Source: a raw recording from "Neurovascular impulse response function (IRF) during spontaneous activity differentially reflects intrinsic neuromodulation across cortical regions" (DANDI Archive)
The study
The authors image the dorsal cortex of awake, head-fixed mice through a wide-field microscope and ask whether the coupling between neuronal activity and blood vessels depends on neuromodulation and arousal, and differs across regions.

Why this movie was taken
It is one of many resting recordings, not chosen for its content; no stimulus is given. Female Thy1-jRGECO1a mouse with a GRAB-NE sensor; one hemisphere, front up, midline at left. Four simultaneous panels of the same field, left to right: neuronal calcium (-4.4 to +11.5% dF/F), norepinephrine (-3.9 to +4.0% dF/F), total hemoglobin, i.e. blood volume (-2.9 to +5.0 uM), deoxyhemoglobin (-5.2 to +2.9 uM). Brighter means more; zero change is a grey, different in each panel. Vessel outlines or dimming in panels 1-2 can be artefacts. Single cells are not resolved. Clip 0 to 37.4 s, 188 frames, about 0.2 s each (two averaged), lightly smoothed; black is outside the mask; motion and bleaching were not corrected for the clip; no spatial scale. Recorded separately: pupil about 0.19 of eye diameter at first, about 0.25 from 15 s, 0.34 to 0.45 from about 31 s; whisking low, somewhat higher from 30 s.

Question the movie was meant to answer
How do calcium, norepinephrine, blood volume and deoxyhemoglobin vary over time and across the cortex, and in relation to one another and to arousal?

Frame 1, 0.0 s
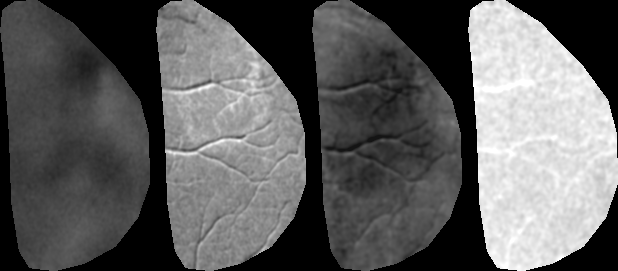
The dorsal cortex of one hemisphere is a sheet of active neurons supplied by surface arteries and drained by veins. Thy1-driven jRGECO1a reports pooled calcium, mainly from excitatory neurons, and GRAB-NE reports extracellular norepinephrine released by locus coeruleus axons. Hemoglobin absorption gives the vascular side. In other work, local activity dilates arterioles, and inflow outpaces oxygen use, so total hemoglobin rises while deoxyhemoglobin is washed out. Norepinephrine rises with arousal and can constrict vessels. This unstimulated recording asks how these influences combine across regions.

At the start the mouse is in a low-arousal state, with a small pupil and little whisking. Neuronal calcium sits near its zero level, with quieter patches in anterolateral and central-posterior cortex. Norepinephrine is near or modestly above its zero level and fairly even; the paired light and dark vessel edges suggest slight movement rather than transmitter release. Blood volume is below its zero level over most of the cortex, lowest along the large vessels and in medial tissue, while deoxyhemoglobin is high almost everywhere. It is highest in the trunks running to the midline, which are probably veins. This pairing suggests low perfusion relative to oxygen use, perhaps the trough of a slow vascular fluctuation; one frame cannot show what preceded it.

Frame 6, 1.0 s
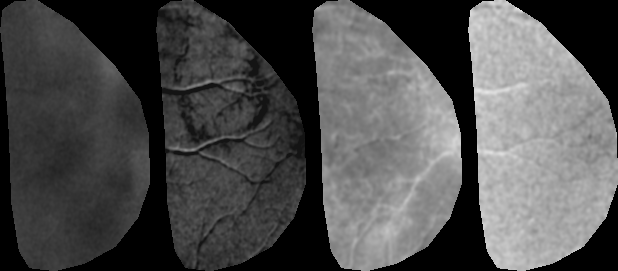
The cortex refills with blood: arteries probably dilate and inflow rises. Blood volume starts increasing at about 0.4 s, earliest laterally, and by 1.0 s is above zero nearly everywhere. A branch running from the lateral edge into posterior cortex stands out in blood volume but not in deoxyhemoglobin, so it is probably an artery, perhaps of the middle cerebral supply. Deoxyhemoglobin stays high until about 0.6 s and then falls, though it remains above zero, especially in the presumed veins. This lag fits fresh blood needing time to wash through, and supports the earlier trough reading.

Neuronal calcium shows only faint, brief patches, including one in medial-central cortex, then settles slightly below zero. The drive may therefore predate the clip. Norepinephrine signal drops below zero as blood volume rises. Waning constriction is possible, but residual hemoglobin absorption and movement, suggested by vessel-edge contrast, could produce part of this rapid fall.

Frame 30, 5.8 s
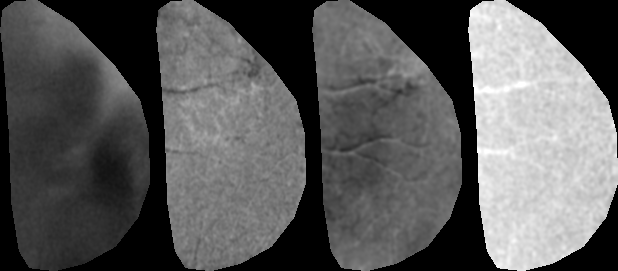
The drowsy cortex is generating brief patches of shared activity while its blood supply swings in and out. Calcium flashes along lateral cortex at 1.6 s, moves posterolaterally at 1.8 s and forms an arc reaching anteromedially by 2.6 s. Medial-central neurons then fire together at 3.6 to 3.8 s. Lateral cortex is active again at 5.0 s but deeply quiet at 5.8 s, when frontal and anterolateral cortex are active. This may be alternating network excitation and silence, perhaps travelling waves.

Blood volume peaks at 1.2 s, dips below zero around 2.2 s, refills to a second peak at 4.0 s and empties to a deeper trough at 5.2 s. The refill is under way before the medial burst and spreads far beyond both burst and arc, so local coupling can explain only part of it and a shared drive is likely. Deoxyhemoglobin moves oppositely, about half a second later, and is high again at 5.8 s; the presumed veins swing most, supporting delayed washout. Swings about 3 s apart are too fast for the slow fluctuation I first suggested.

Norepinephrine signal mirrors blood volume, falling at 3.4 s and recovering by 5 to 6 s. Constriction is possible, but with a small, steady pupil, residual hemoglobin absorption is a strong alternative.

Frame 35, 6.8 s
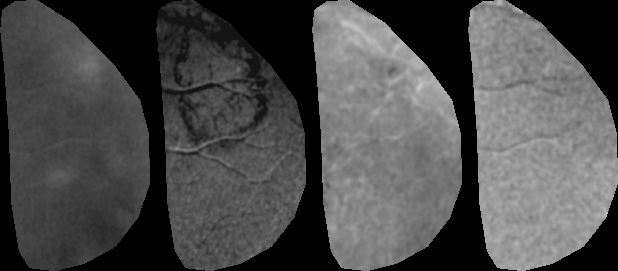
The cortex refills from another trough, and fresh blood now washes deoxygenated blood out of its veins. Calcium activity shifts from anterolateral to medial-central cortex at 6.0 to 6.4 s while lateral cortex stays quieter. It then fades to small anterolateral and posteromedial patches.

The hemisphere as a whole was emptiest at about 5.2 s, but medial cortex reaches its low only at 6.0 s, when frontal cortex has already refilled to about zero. Frontal filling is strong by 6.2 s, and blood volume exceeds zero nearly everywhere by 6.6 s. Frontal tissue began recovering before its neurons fired at 5.8 s, and filling spreads beyond the active patches, so a shared vascular or neural drive is likely; the later medial filling does follow medial firing, as neurovascular coupling predicts. Deoxyhemoglobin drops mainly after 6.4 s, to below zero; the presumed veins change from brighter than the tissue to no longer standing out, further supporting delayed washout.

Norepinephrine signal falls abruptly at 6.4 s, most deeply along anterior vessels. That vascular pattern and the simultaneous filling favour hemoglobin absorption plus movement over transmitter clearance.

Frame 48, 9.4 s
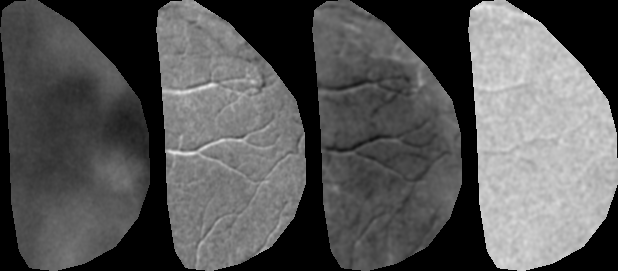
The drowsy cortex goes through another cycle of emptying and refilling around bursts of shared neuronal activity. Medial and central neurons become active together at 7.6 s while lateral cortex stays quiet. The calcium rise contracts to a central patch at 8.0 s, a compact posterolateral spot fires at 8.2 s, and almost the whole cortex falls quiet at 8.6 s. Frontal and anterolateral neurons then rebound in a strong burst at 8.8 s, shrinking to an anterolateral spot at 9.0 s, before a posterolateral patch appears at 9.4 s. A field-wide silence followed at once by a regional burst resembles a down state ending locally.

Blood volume falls below zero by 7.4 s, is lowest at 7.6 s, refills at 8.6 s and empties again by 9.4 s. Refilling about 1 s after the medial burst fits neurovascular coupling. Its whole-field extent and speed suggest a shared drive, perhaps with movement contributing. Deoxyhemoglobin lags the first emptying, recovering only to about zero at 8.0 s, but is already above zero at 9.4 s.

Norepinephrine signal again mirrors blood volume with the pupil still small, favouring absorption. Calcium does not: the 9.4 s emptying brings no medial rise, so the 7.6 s burst is probably neuronal.

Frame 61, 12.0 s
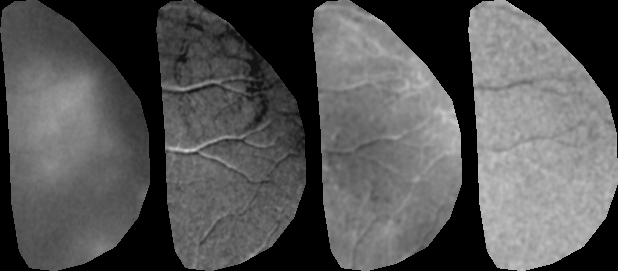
The drowsy cortex swings from deep local quiet to a large shared burst. Anterolateral neurons fall silent at 10.2 s, with calcium at or below the bottom of the measured range, then rebound strongly by 10.6 to 10.8 s while posterolateral cortex is quiet. Activity moves to posterolateral cortex at 11.2 s and fades by 11.6 s. At 11.8 to 12.0 s a broad medial-central population fires together, much as at 7.6 s. This pattern probably reflects down and up states recurring in preferred networks.

Blood volume bottoms at about 9.6 s and refills in steps, with medial tissue lagging. By 12.0 s it is highest laterally, including the presumed artery. This filling could follow the 10.8 s anterolateral activity, but not the simultaneous medial burst, whose mismatched location also argues against a blood artefact. Deoxyhemoglobin peaks near 10.0 s, then falls to slightly below zero, the presumed veins turning darker than the tissue.

Norepinephrine signal drops as blood fills, most along anterior vessels, favouring absorption. It wavers by about 1% from one frame to the next near 11.8 s, with bright-and-dark vessel edges, so movement contributes and such brief flickers should not be read as release.

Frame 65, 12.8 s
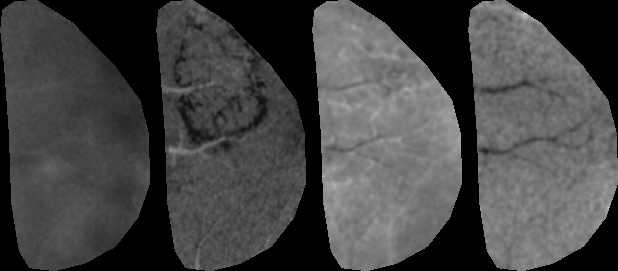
The burst ends and cortical perfusion now outpaces oxygen use. Medial-central calcium fades over 12.2 to 12.4 s and falls to about zero or slightly below by 12.6 s. Posterolateral neurons become deeply quiet at 12.6 s and partly recover by 12.8 s, leaving only a faint posteromedial patch. This probably reflects a shared up state collapsing into a down state.

Blood volume stays high while the neurons quiet. The lateral lead at 12.2 s gives way to near-even filling as medial tissue catches up, and the presumed lateral artery stands out less. Medial filling within a second of the medial burst fits neurovascular coupling, on top of the wider inflow already under way. Deoxyhemoglobin falls steadily from 12.4 s to well below zero, furthest in the presumed veins and anterior tissue, again fitting delayed washout. Those veins also look low in total hemoglobin, which washout alone does not predict; movement or imperfect spectral separation may contribute.

Norepinephrine signal stays low, deepest along a ring-like anterior vascular network, favouring absorption over transmitter clearance.

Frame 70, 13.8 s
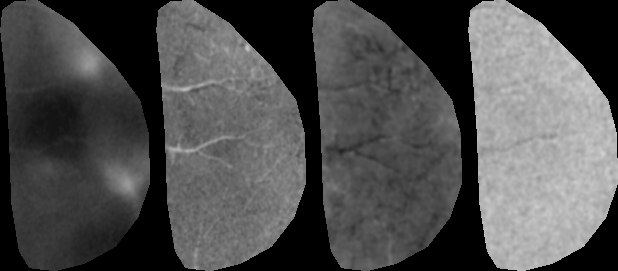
The drowsy cortex flips from silence to a brief lateral burst, while its vascular bed empties. Calcium rises posterolaterally at 13.0 s, then fills lateral cortex, with a weaker frontal rise, at 13.2 s before fading. Medial-central neurons become progressively quieter through 13.8 s, when two compact patches fire, anterolateral and posterolateral. These probably reflect separate networks entering up and down states at different times. Falling absorption would lift fluorescence broadly, so the medial drop is probably neuronal.

Blood volume falls from 13.2 s, earlier in lateral than medial tissue, and ends below zero. It could follow the 12.6 s quieting, but its breadth again favours a shared vascular drive; any filling from the lateral burst has yet to appear. Deoxyhemoglobin climbs above zero, the presumed veins lagging the tissue as expected if blood drains into them later.

Norepinephrine signal rises to about zero and the anterior ring fades as blood leaves, again favouring absorption; the bright vessel edges at 13.4 s suggest some movement too.

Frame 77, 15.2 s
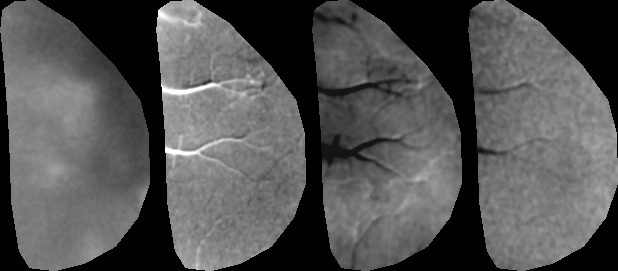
The cortex passes from a local burst to a much wider one as the pupil begins to widen. Anterolateral neurons collapse by 14.0 s into silence below the measured range. Posterolateral neurons keep firing, and calcium spreads medially from them by 14.4 s. Activity is low at 14.8 s, then at 15.2 s calcium rises by 2 to 5% across medial, central and posterior cortex, leaving only the lateral and anterolateral edge near zero. This probably reflects up and down states shifting between networks, here with rising arousal.

Blood volume recovers frontally by 14.4 s while frontal neurons are silent, which local coupling does not explain, then posterolaterally by 14.8 to 15.0 s, under a second after posterolateral firing, which it does. Deoxyhemoglobin stays high through 14.8 s, then falls by almost 3 uM within 0.4 s as blood washes through.

From 15.0 s the presumed veins lose total hemoglobin abruptly, and at 15.2 s their norepinephrine signal brightens. They darken across their full width rather than as paired light and dark edges, which favours venous emptying or compression over sideways movement. Tissue norepinephrine signal rises about 1% between 15.0 and 15.2 s while mean blood volume barely changes, so absorption does not explain it; with the pupil wider from 15 s, a small arousal-linked release is plausible.

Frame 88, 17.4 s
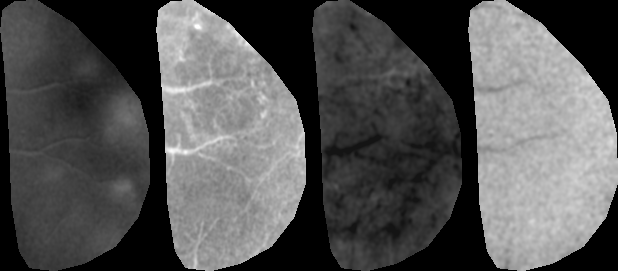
The cortex sustains its widest burst so far, receives a brief local blood response, and then its vascular bed empties. Calcium is above zero in every region by 15.6 s, strongest in anteromedial cortex, and stays raised there at 16.0 s while posterolateral neurons fall quiet. It returns to about zero only by 16.8 s. Firing then becomes two separate lateral patches by 17.4 s while most other tissue falls below zero, probably another network switch.

Blood volume fills posteriorly to a peak at 15.8 s, with the presumed lateral artery prominent. Frontal tissue empties first, yet a small branching vessel beside the former calcium peak brightens at 16.0 to 16.6 s, about a second later. This strengthens the case for local neurovascular coupling. Almost the whole field is below zero by 17.4 s, even near the lateral patches. Deoxyhemoglobin falls until about 16.2 s, then climbs above zero by 17.4 s, the presumed veins lagging.

Norepinephrine signal drops to about -1.2% at 15.8 to 16.0 s as blood fills and climbs above zero as it leaves, so absorption still shapes it. Yet for the same blood volume it now tends to lie more than half a percent higher than before 15 s, so a modest arousal-linked release probably persists beneath the swings.

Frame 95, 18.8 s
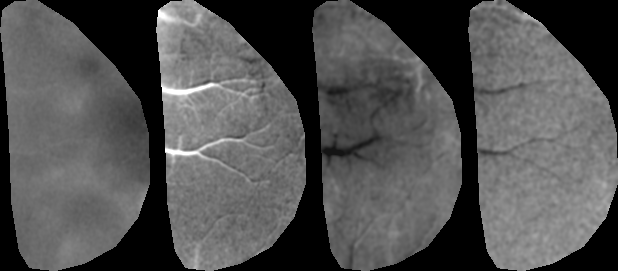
The cortex restarts its inflow, flushes out deoxygenated blood and ends in a broad activity rise. The lateral calcium patches vanish by 17.6 s. A posteromedial patch fires from 17.8 to 18.6 s while lateral neurons fall silent. At 18.8 s calcium rises above zero nearly everywhere except laterally and in a small anterolateral spot, probably a shared up state.

Blood volume recovers from 17.8 s, first along anterolateral vessels that do not stand out in deoxyhemoglobin, so probably arteries. Lateral and posterior tissue fill by 18.4 s, perhaps following the earlier lateral firing, though anterior filling lacks an obvious local trigger. Deoxyhemoglobin peaks at 18.0 s, then falls below zero; the presumed veins go from darker to brighter than tissue and back, clearly supporting delayed washout.

Norepinephrine signal falls with filling, deepest along anterior vessels, favouring absorption. At 18.8 s it brightens in the presumed veins as their total hemoglobin drops, as at 15.2 s; movement may contribute, and could inflate the calcium rise.

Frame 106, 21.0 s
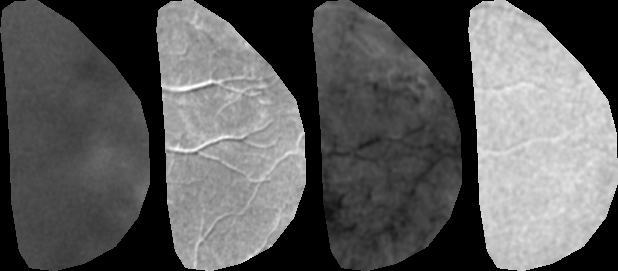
The cortex extends its shared burst across the hemisphere, falls quiet, and then its vascular bed empties. Calcium stays raised at 19.2 s and at 19.6 s stands 2 to 4% above zero in every region, strongest in medial-central cortex and at the posterior margin. This persistence makes a neuronal rise more likely than the movement I suspected at 18.8 s. By 20.0 s posterolateral neurons are quiet while anterolateral ones fire. A compact posterolateral focus flashes at 20.4 s, then activity declines, probably as networks enter down states at different times.

Medial tissue, which had held less blood than its surroundings, catches up by 19.6 to 20.0 s, a small local gain that fits coupling to the medial firing. Blood volume then falls, first frontally by 20.2 s and nearly everywhere by 20.6 s. The presumed lateral artery becomes darker than tissue, suggesting constriction, and even this strong, widespread burst brings no hemisphere-wide filling. Deoxyhemoglobin is low until 20.2 s, then surges; the presumed veins brighten only by 21.0 s, again lagging.

Norepinephrine signal rises above zero as blood leaves, including along that emptied artery, favouring reduced absorption; with the pupil steady, further release is possible but unproven.

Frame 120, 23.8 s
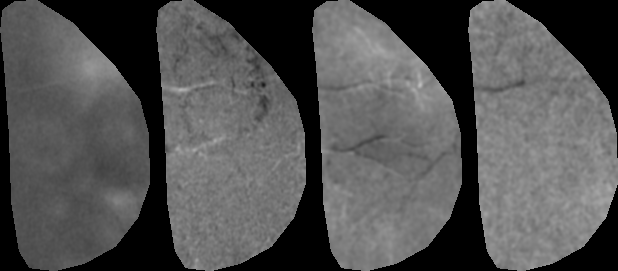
The cortex makes a false start at refilling, falls into wide silence as it empties again, then restores inflow from the anterolateral side. At 21.4 s calcium rises slightly in frontal and lateral patches, and a compact posterolateral focus fires at 21.6 to 21.8 s. Blood volume partly recovers, most along anterolateral vessels, then falls to a trough at 22.4 s. By 22.8 s neurons are deeply quiet across medial, lateral and posterior cortex, with only frontal cortex still near zero. So broad a drop may be a shared down state, although deoxyhemoglobin peaks at the same moment and could add dimming.

Frontal and anterolateral tissue refills first by 23.4 s, about a second after anterolateral firing at 22.2 s. This supports neurovascular coupling, but filling spreads nearly field-wide by 23.8 s, implying a shared drive too. Deoxyhemoglobin peaks at 22.8 s, then falls below zero; the anterior presumed vein clears before the central one, as expected if fresh blood arrives anteriorly first. Anterolateral and posterolateral neurons are active again at 23.6 to 23.8 s.

Norepinephrine signal brightens in the anterior ring at the trough and darkens anteriorly with filling, again favouring absorption, with some movement near 22.0 s.

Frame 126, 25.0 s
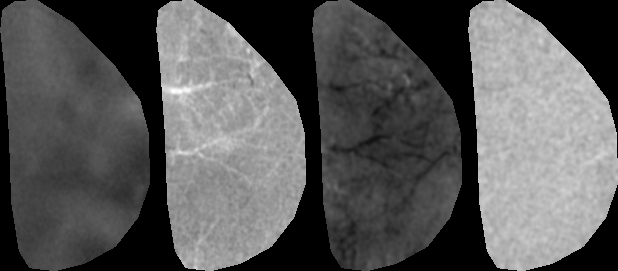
The cortex loses its newly restored blood volume while frontal and lateral networks flicker between firing and silence. The compact anterolateral calcium patch broadens over frontal and anterolateral cortex at 24.0 s and fades by 24.4 s, while the posterolateral patch is already fading. Lateral-edge neurons fire at 24.2 s and a larger lateral population at 24.8 s, each brief. By 25.0 s posterolateral tissue is quiet, probably as another brief up state ends.

Blood volume slips anteriorly from 24.0 s and falls steeply everywhere after 24.2 s, to a trough near 24.8 s. The presumed lateral artery becomes darker than tissue, suggesting renewed constriction. Small anterolateral vessels beside the recent activity stay relatively bright, perhaps a local coupled response, but movement could sustain that contrast. The wider emptying overrides any response to the 24.2 s firing. Deoxyhemoglobin climbs from 24.6 s and is above zero by 25.0 s, with the anterior presumed vein lagging the tissue.

At 24.2 s the presumed veins stand out in both fluorescence signals while tissue norepinephrine signal is still low, favouring reduced absorption or movement. The later tissue-wide rise tracks blood loss, so norepinephrine-driven constriction remains possible but unproven.

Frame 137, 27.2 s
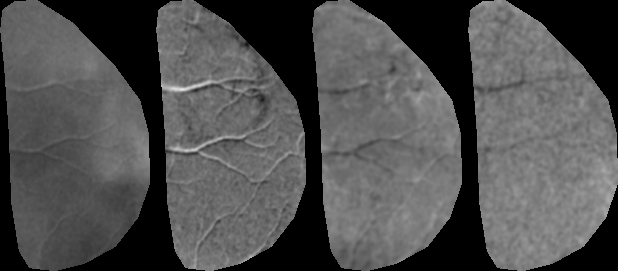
The cortex refills from its trough, starting anteriorly, while neuronal activity switches between networks. A posterolateral patch fires at 25.6 s. At 25.8 s central neurons fall quiet while frontal and lateral-edge neurons are active, and a lateral patch follows at 26.0 s. At 26.4 to 26.6 s calcium rises modestly across nearly the whole cortex, then contracts. By 27.2 s a broad lateral population fires beside quiet posterolateral tissue, probably adjacent up and down states.

Blood volume rises above zero anteriorly by 25.8 s, most in small anterolateral vessels. Frontal recovery begins at about 25.2 s, before frontal calcium rises at 25.8 s, so local coupling does not readily explain this lead; a shared vascular drive is likelier. Medial tissue and presumed veins dip at 26.4 s before near-even filling. Deoxyhemoglobin peaks at 25.4 s, then falls below zero; the anterior presumed vein turns darker than tissue before the central one, again fitting anterior-first washout.

Norepinephrine signal falls with filling but rebounds at 26.4 s, brightest in those veins, favouring reduced absorption or movement, which could also inflate the broad calcium rise then.

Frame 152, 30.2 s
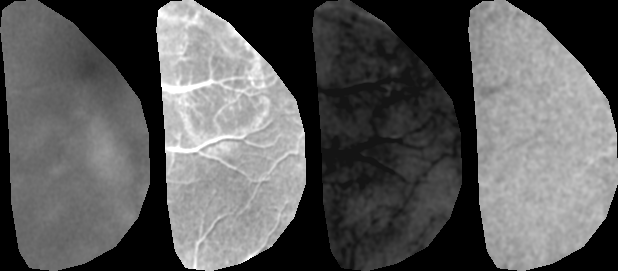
The cortex empties, briefly refills, then loses more blood than at any trough described so far, as whisking begins to rise. Calcium rises modestly in every region at 28.0 to 28.4 s, with brighter central, anterolateral and posterolateral patches. A lateral patch follows at 28.8 s and activity shifts posterolaterally by 29.6 s, while anterolateral neurons fall deeply quiet. By 30.2 s a lateral population is active again amid another broad modest rise.

Blood volume bottoms at 28.0 s, with the presumed lateral artery dark, and refills by 28.8 s, most along frontal vessels rather than over the earlier patches, so a shared drive is likely. It then falls everywhere, even beside the active lateral neurons, suggesting strong constriction. Deoxyhemoglobin drops at 28.8 s and climbs back only to about zero by 30.2 s, less than after earlier troughs, with the anterior presumed vein lagging.

Norepinephrine signal is now strongly raised in tissue and brightest along the anterior ring and veins. This is only slightly more than so deep an emptying would produce through reduced absorption, judging from earlier troughs, so absorption is probably the main cause and any release small. Constriction driven by norepinephrine therefore remains unproven here.

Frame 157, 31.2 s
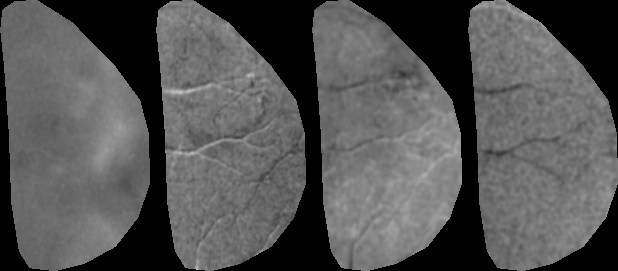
The cortex redilates and flushes out deoxygenated blood as lateral networks reactivate. Lateral calcium fades after 30.4 s, an anterolateral patch fires at 30.6 s, and posterolateral neurons fall quiet by 30.8 s. By 31.0 s calcium rises broadly, strongest in a lateral band. Blood is refilling by then, which should dim fluorescence, so this rise is probably neuronal.

Blood volume climbs from 30.4 s and by 31.0 s exceeds zero first in lateral and posterior tissue, not anteriorly as in several earlier refills. This follows the 30.2 s lateral burst by under a second, consistent with neurovascular coupling on top of a shared drive. The presumed lateral artery turns from darker to brighter than tissue, suggesting relaxed constriction. Deoxyhemoglobin peaks near 30.4 s, then drops below zero, the presumed veins clearing last.

Norepinephrine signal falls slightly below zero by 31.2 s as blood returns, and that artery turns dark in it. The fall is about what the refilling predicts, supporting absorption as the main cause of the 30.2 s peak.

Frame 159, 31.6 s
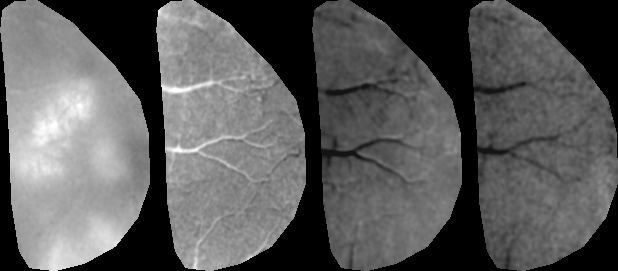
The cortex moves from local flickers into a broad burst as arousal rises. Calcium lifts across most of the cortex at 31.4 s, with anterolateral, lateral and posterolateral patches. By 31.6 s activity has extended into strong central and medial patches, while the far lateral edge stays quieter. With the pupil wider and whisking somewhat higher, this probably reflects arousal-linked network recruitment. Its patchy form and strength argue against movement or reduced absorption alone.

Blood volume falls from 31.4 s, anteriorly first, and is about or below zero over most of the cortex by 31.6 s; any coupled filling has yet to appear. Deoxyhemoglobin falls further below zero. The presumed veins become very dark in both, suggesting venous emptying on top of washout, or movement.

Norepinephrine signal jumps above zero by 31.4 s, while lateral and posterior blood volume is still raised. Absorption explains this less well, so arousal-linked release is plausible again, perhaps promoting constriction. However, the brightest rise lies along the veins and frontal edge, so movement and absorption still contribute.

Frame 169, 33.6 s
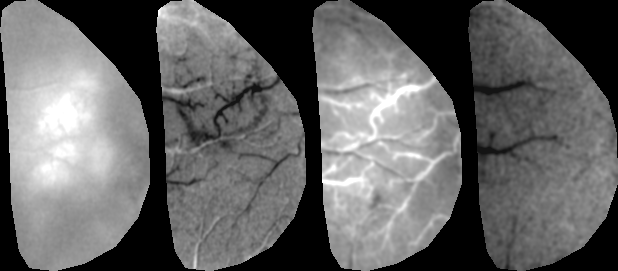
The aroused cortex holds a raised level of activity and mounts the strongest arterial filling of the clip so far. Calcium no longer returns to baseline: it stays at least 3% above zero in every region, with central and medial neurons reaching 8 to 10% at 32.2 to 32.6 s while the posterolateral patch recedes. A dip at 33.0 s still leaves it above any earlier level before the central surge returns. The rise persists amid filling, so it is probably neuronal.

Blood volume stays low until 32.4 s. About a second after the burst strengthened, a branching anterolateral vessel and medial branches fill, followed by the presumed lateral artery. None stands out in deoxyhemoglobin, so they are very probably arteries dilating. Local coupling fits filling beside active tissue, with a shared drive adding the posterior response. Deoxyhemoglobin stays far below zero, as inflow outpaces oxygen use; presumed veins regain total hemoglobin but stay low in it, indicating oxygenated blood.

Norepinephrine signal peaks at 32.2 to 32.6 s, highest in frontal and medial cortex, and does not fall as filling starts, supporting arousal-linked release. It falls by 33.0 s mainly as absorption darkens the filled arteries. For this much blood it remains well above its earlier level, so release probably continues; movement adds vessel edges.

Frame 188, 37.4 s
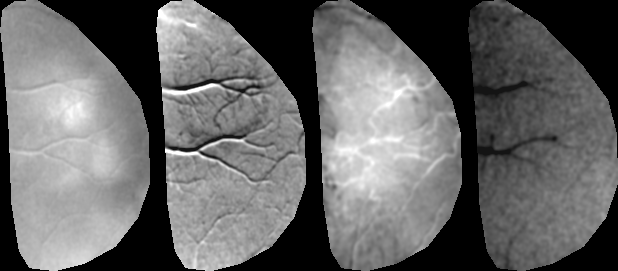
The aroused cortex turns sustained activity into sustained, regionally uneven hyperemia. Posterolateral and posteromedial neurons surge at 34.2 s, and central cortex joins them by 34.4 s at the strongest level of the clip. Activity extends laterally at 35.6 s. Calcium falls widely at 36.2 s yet stays 2 to 6% above zero, then recovers by 37.0 s, with compact anterolateral and lateral patches at 37.4 s.

The arteries stay filled beyond 36 s. Medial-central tissue fills most strongly at 35.4 to 36.0 s, by about 4 uM, fitting neurovascular coupling to strong local firing. Frontal calcium is raised almost as much as lateral and posterolateral calcium, yet frontal blood volume averages near zero while those regions gain about 1.5 uM, so coupling probably differs by region. By 37.4 s the arteries stand out less but central tissue remains filled, suggesting that arterial dilation is easing while blood persists in smaller vessels. Deoxyhemoglobin stays below zero, lowest in the presumed veins: inflow continues to outpace oxygen use.

Norepinephrine signal is low over filled arteries and central tissue, favouring absorption, but positive in frontal cortex, where little blood has entered. Allowing for blood volume it stays raised nearly everywhere, so release probably continues with the wide pupil. It does not prevent central dilation, though it might help restrain frontal filling. Paired vessel edges at 37.4 s show movement.

